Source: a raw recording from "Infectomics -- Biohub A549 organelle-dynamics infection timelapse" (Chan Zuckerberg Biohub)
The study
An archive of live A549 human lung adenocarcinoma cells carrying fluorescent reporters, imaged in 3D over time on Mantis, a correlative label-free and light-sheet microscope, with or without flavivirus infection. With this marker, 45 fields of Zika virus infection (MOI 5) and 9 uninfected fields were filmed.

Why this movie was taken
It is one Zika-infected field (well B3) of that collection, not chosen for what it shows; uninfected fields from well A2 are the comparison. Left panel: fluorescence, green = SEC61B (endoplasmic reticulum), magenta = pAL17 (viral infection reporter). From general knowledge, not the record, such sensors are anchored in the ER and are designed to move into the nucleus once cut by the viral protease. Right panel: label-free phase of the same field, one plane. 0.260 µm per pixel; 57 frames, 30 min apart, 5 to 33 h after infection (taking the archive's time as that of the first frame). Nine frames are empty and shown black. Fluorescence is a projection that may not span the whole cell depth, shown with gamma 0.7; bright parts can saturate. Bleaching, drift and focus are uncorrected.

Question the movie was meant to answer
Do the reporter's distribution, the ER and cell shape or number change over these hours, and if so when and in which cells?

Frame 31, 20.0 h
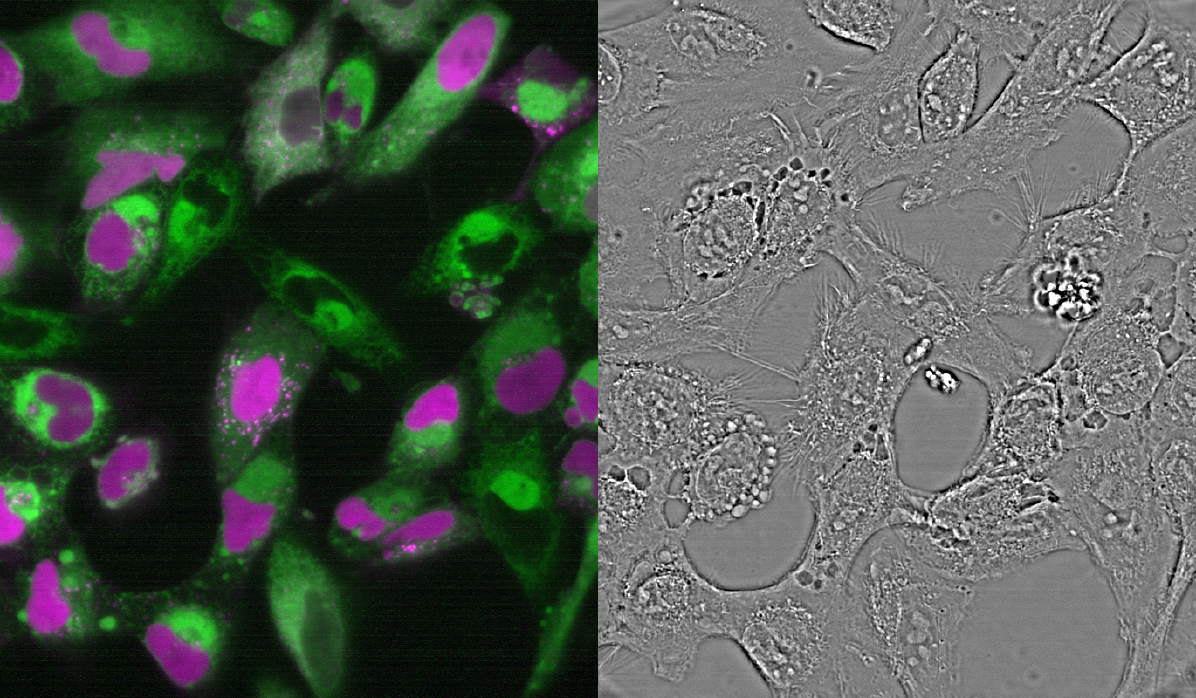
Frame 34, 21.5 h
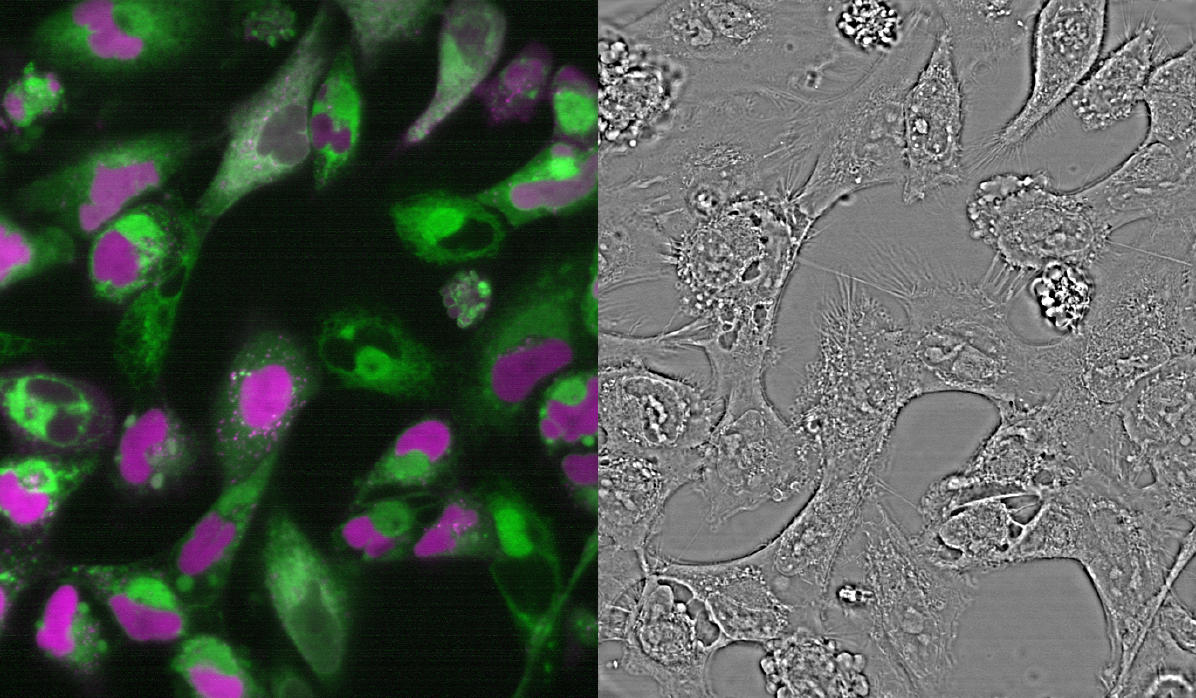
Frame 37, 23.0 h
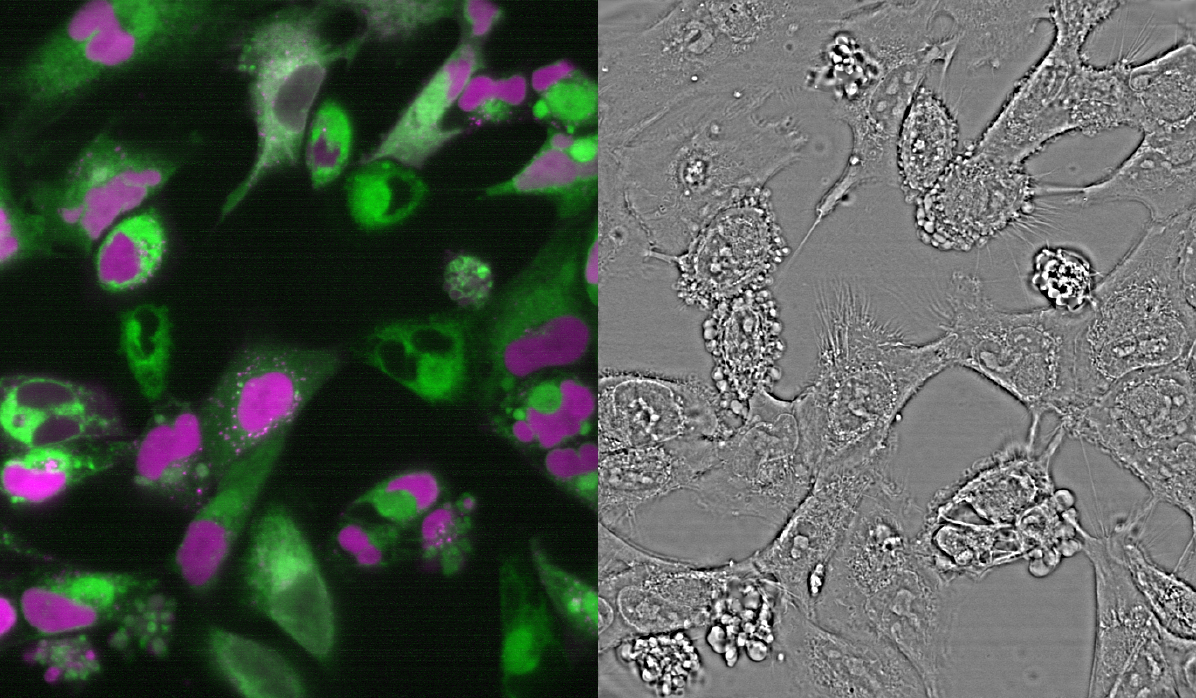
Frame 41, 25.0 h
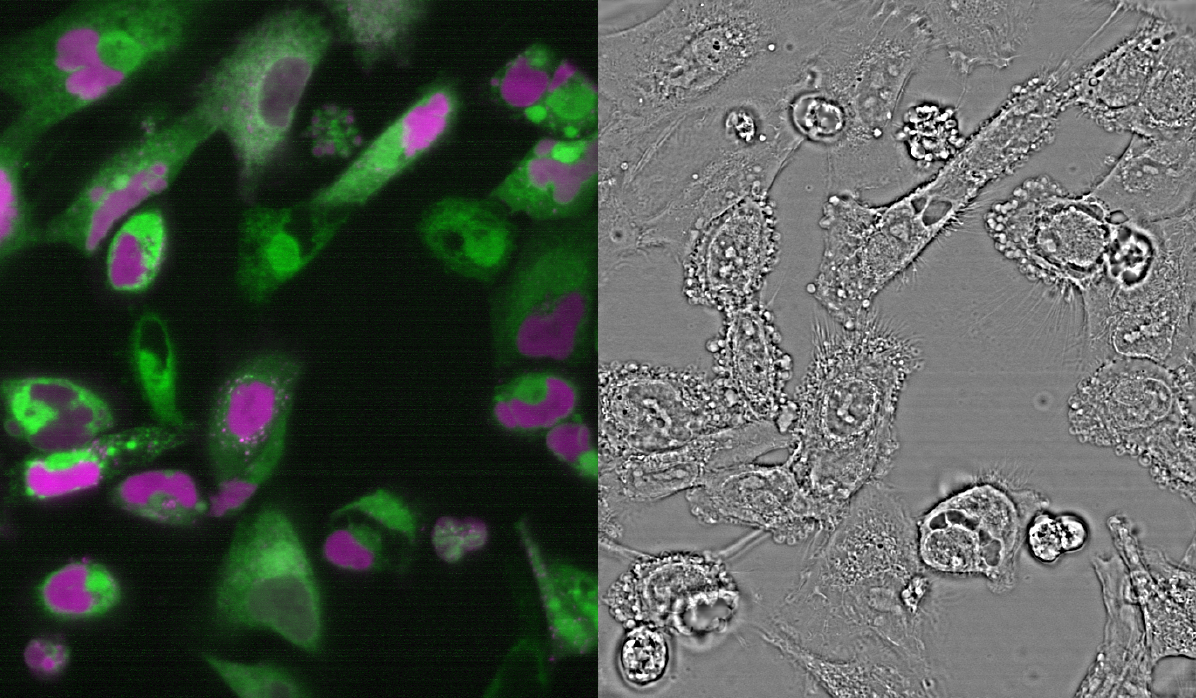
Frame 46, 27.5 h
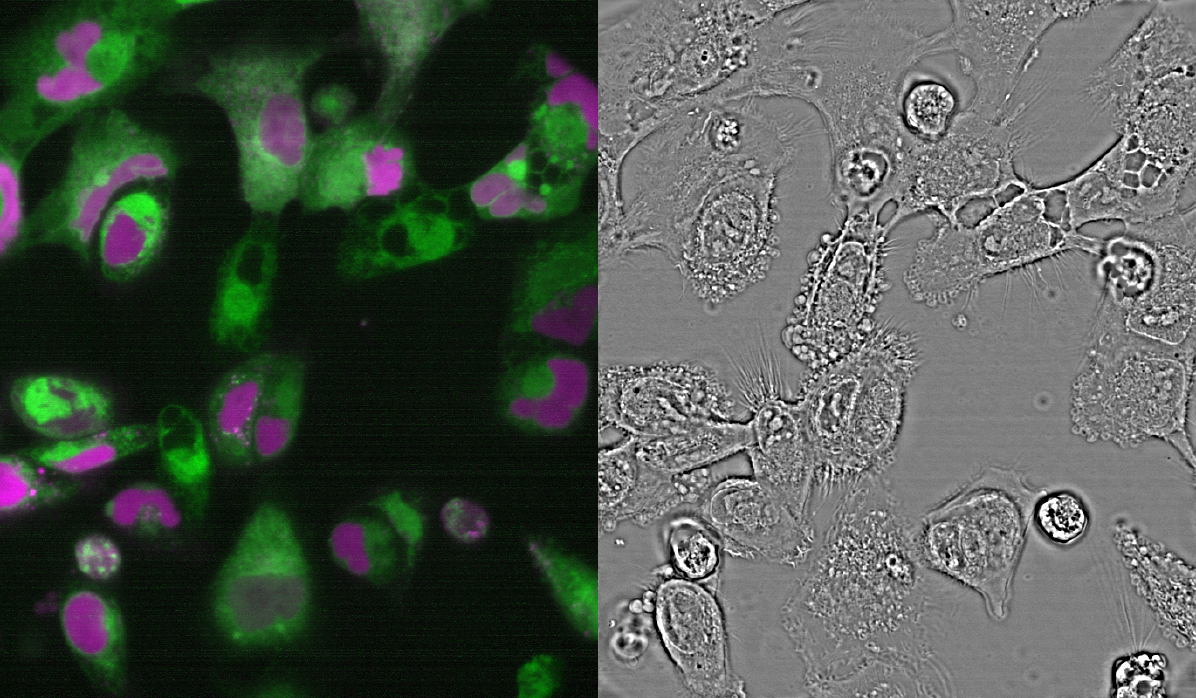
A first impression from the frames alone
A non-dividing cell loses its nuclear pAL17 to an ER-free periphery, then survives 11 h with a partitioned, shrinking nucleus. At 20 h the nucleus is filled with pAL17. By 21-21.5 h it is clearly dimmer, SEC61B still rings it, and pAL17 forms a haze outside the main ER. No division follows. SEC61B then splits the dark interior into lobes, one lobe regains some pAL17, and by 31-33 h a small crescent remains beside very dense ER. Soluble reporter escaping while an ER ring persists fits nuclear envelope rupture, perhaps with repair, possibly caused by the ER mass pressing on the nucleus. Mitotic entry and slippage is the main alternative, because chromosome-like clumps appear in phase. Either would be an unusual outcome in a cell that stays alive.

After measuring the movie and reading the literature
Infected cell's nucleus leaks without dividing
In one Zika-infected cell the nucleus abruptly lost its hold on a fluorescent protein, which spread evenly through the flat cell; the cell did not divide, refilled its nucleus only weakly, and stayed attached for eleven hours while the nucleus shrank, but whether the nucleus broke or a division failed cannot be decided.

What could not be tested comes first: there is no chromatin, spindle, lamina or rupture marker, and only a projection with one phase plane. The cause therefore stays open.

The event itself is real, in one cell. A cell that began with a SEC61B rod across its nucleus had, by 20 h, a kidney-shaped nucleus full of pAL17 folded around a compact ER mass. Between 20.5 and 21.5 h the nuclear signal fell about threefold and the same level appeared over the ER-poor periphery: the nucleus/periphery ratio fell from 4-10 to 1.0. Most signal stayed within the cell and neighbouring nuclei did not dim. A projection, focus shift or bleaching would not do this. The projection could, however, blur the later recovery: pAL17 over the ER mass equalled or exceeded that in the lobes until about f39, so part of the rise may be thickness.

The first reader's main argument was that an ER ring persisted. That does not separate rupture from mitosis. An infected A4 cell showed uniform pAL17 and the same ringed, split lobes, then divided within about an hour. Two divisions in the main movie also flooded the cell with pAL17. All four other infected losses that I could follow, deaths aside, were divisions (3) or rounding (1). A grainy chain or rosette appeared in our cell exactly at 21.5 h, contrast rising from about 65 to 104. It could be chromosomes, though the same measure missed the A4 plate.

Against ordinary mitosis, this cell stayed spread for five frames (circularity 0.44-0.59), whereas two dividing cells were compact one frame after loss (0.72, 0.76). A sharp nuclear border remained, and nucleolus-like bars lay in the same place before and after. Three divisions refilled brightly within 1-1.5 h; here the lobes reached about half, and full concentration returned only in a remnant of about 170-400 px near 33 h. There was no furrow, and the cell was still attached at the end.

I put interphase rupture at about 45% and failed mitosis with slippage at about 45%. Pressure from the ER mass is untested inference. No clear second case appeared in five other movies with an imperfect detector, so neither frequency nor dependence on infection can be judged.

The record has no paper. The nearest opened papers report bean-shaped nuclei beside Zika viroplasms (PMC8699624) and pore and envelope changes (PMC7354628). Rupture and repair are known in uninfected cells (abstracts). What is left as new is one timed, undivided loss of nuclear retention. A histone marker with a rupture sensor would decide.

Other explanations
1. Mitotic entry that failed, then slippage: about 45%. FOR: pAL17 floods the cell in true mitosis too, dimming one frame earlier as here (main f24-25, f33-34); ringed split lobes in A4 at f21, which divides by f23; chain or rosette with contrast up about 1.5-fold; a partitioned nucleus is expected after slippage. AGAINST: no rounding over five frames, persistent phase border, weak refilling, an earlier bar in the same place. The contrast measure did not rise in the A4 plate (44-54), so it can neither identify nor exclude chromosomes.
2. Loss of nuclear pore function or import, for instance nucleoporin cleavage: about 6%. FOR: pore damage is published for Zika (PMC7354628). AGAINST: loss completes in about 1 h and other bright infected nuclei hold their signal.
3. Early dying cell: about 3%. AGAINST: remains attached to 33 h.
4. Projection, focus, bleaching or overlapping neighbour: about 1% for the loss itself. AGAINST: neighbours stay bright, haze fills this cell's own outline, most signal is kept.

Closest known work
Nearest opened: PMC8699624 (passages): toroidal ER viroplasm beside a bean-shaped nucleus in most Zika-infected cells at 24 h; the few mitoses looked normal. Same: the geometry. Differs: no leak or failed mitosis in the passages read. Left as new: a timed single-cell loss of nuclear retention without division, n = 1.
PMC7354628 (opened, passages): Zika/dengue NS3 alters nucleoporins; EM shows distended nuclear envelope; introduction cites kidney-shaped nuclei and extrusion sites. Differs: fixed cells, no live leak in the passages read.
PMC10754076 (opened, word search only, no match): live ER concentration into a perinuclear compartment.
PMC13517270 (opened, word search only, no match): NS3 and replication compartment.
PMC13761373, PMC8657813, PMC9617480 (abstracts only): interphase nuclear envelope rupture and repair in uninfected cells.
PMC9640912 (abstract only): live ER reporter in dengue infection.

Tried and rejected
- First detector of nuclear dimming too loose. The second, requiring spread, recovered the target (f31-34, f32-34) but flagged many moving cells; 57 infected and 26 uninfected late candidates viewed.
- Main candidates at f25 and f34 were divisions with daughters and served as comparisons.
- B4 cell f36-37: identity lost. A4 cell f23-29 (552,492): lost nuclear signal and rounded, not counted.
- ER ring rejected as proof of interphase (A4 mitosis shows it).
- First-frame footprints of the dividing cells (18,265 px, circularity 0.22; 13,576 px, 0.34) may include touching neighbours, so the size of their shrinkage is not claimed; only their compact next-frame shape is used.
- Phase contrast of the A4 plate was not raised (44-54), so that measure cannot identify chromosomes.
- Lobe segmentation unreliable in many frames; only clear frames quoted.

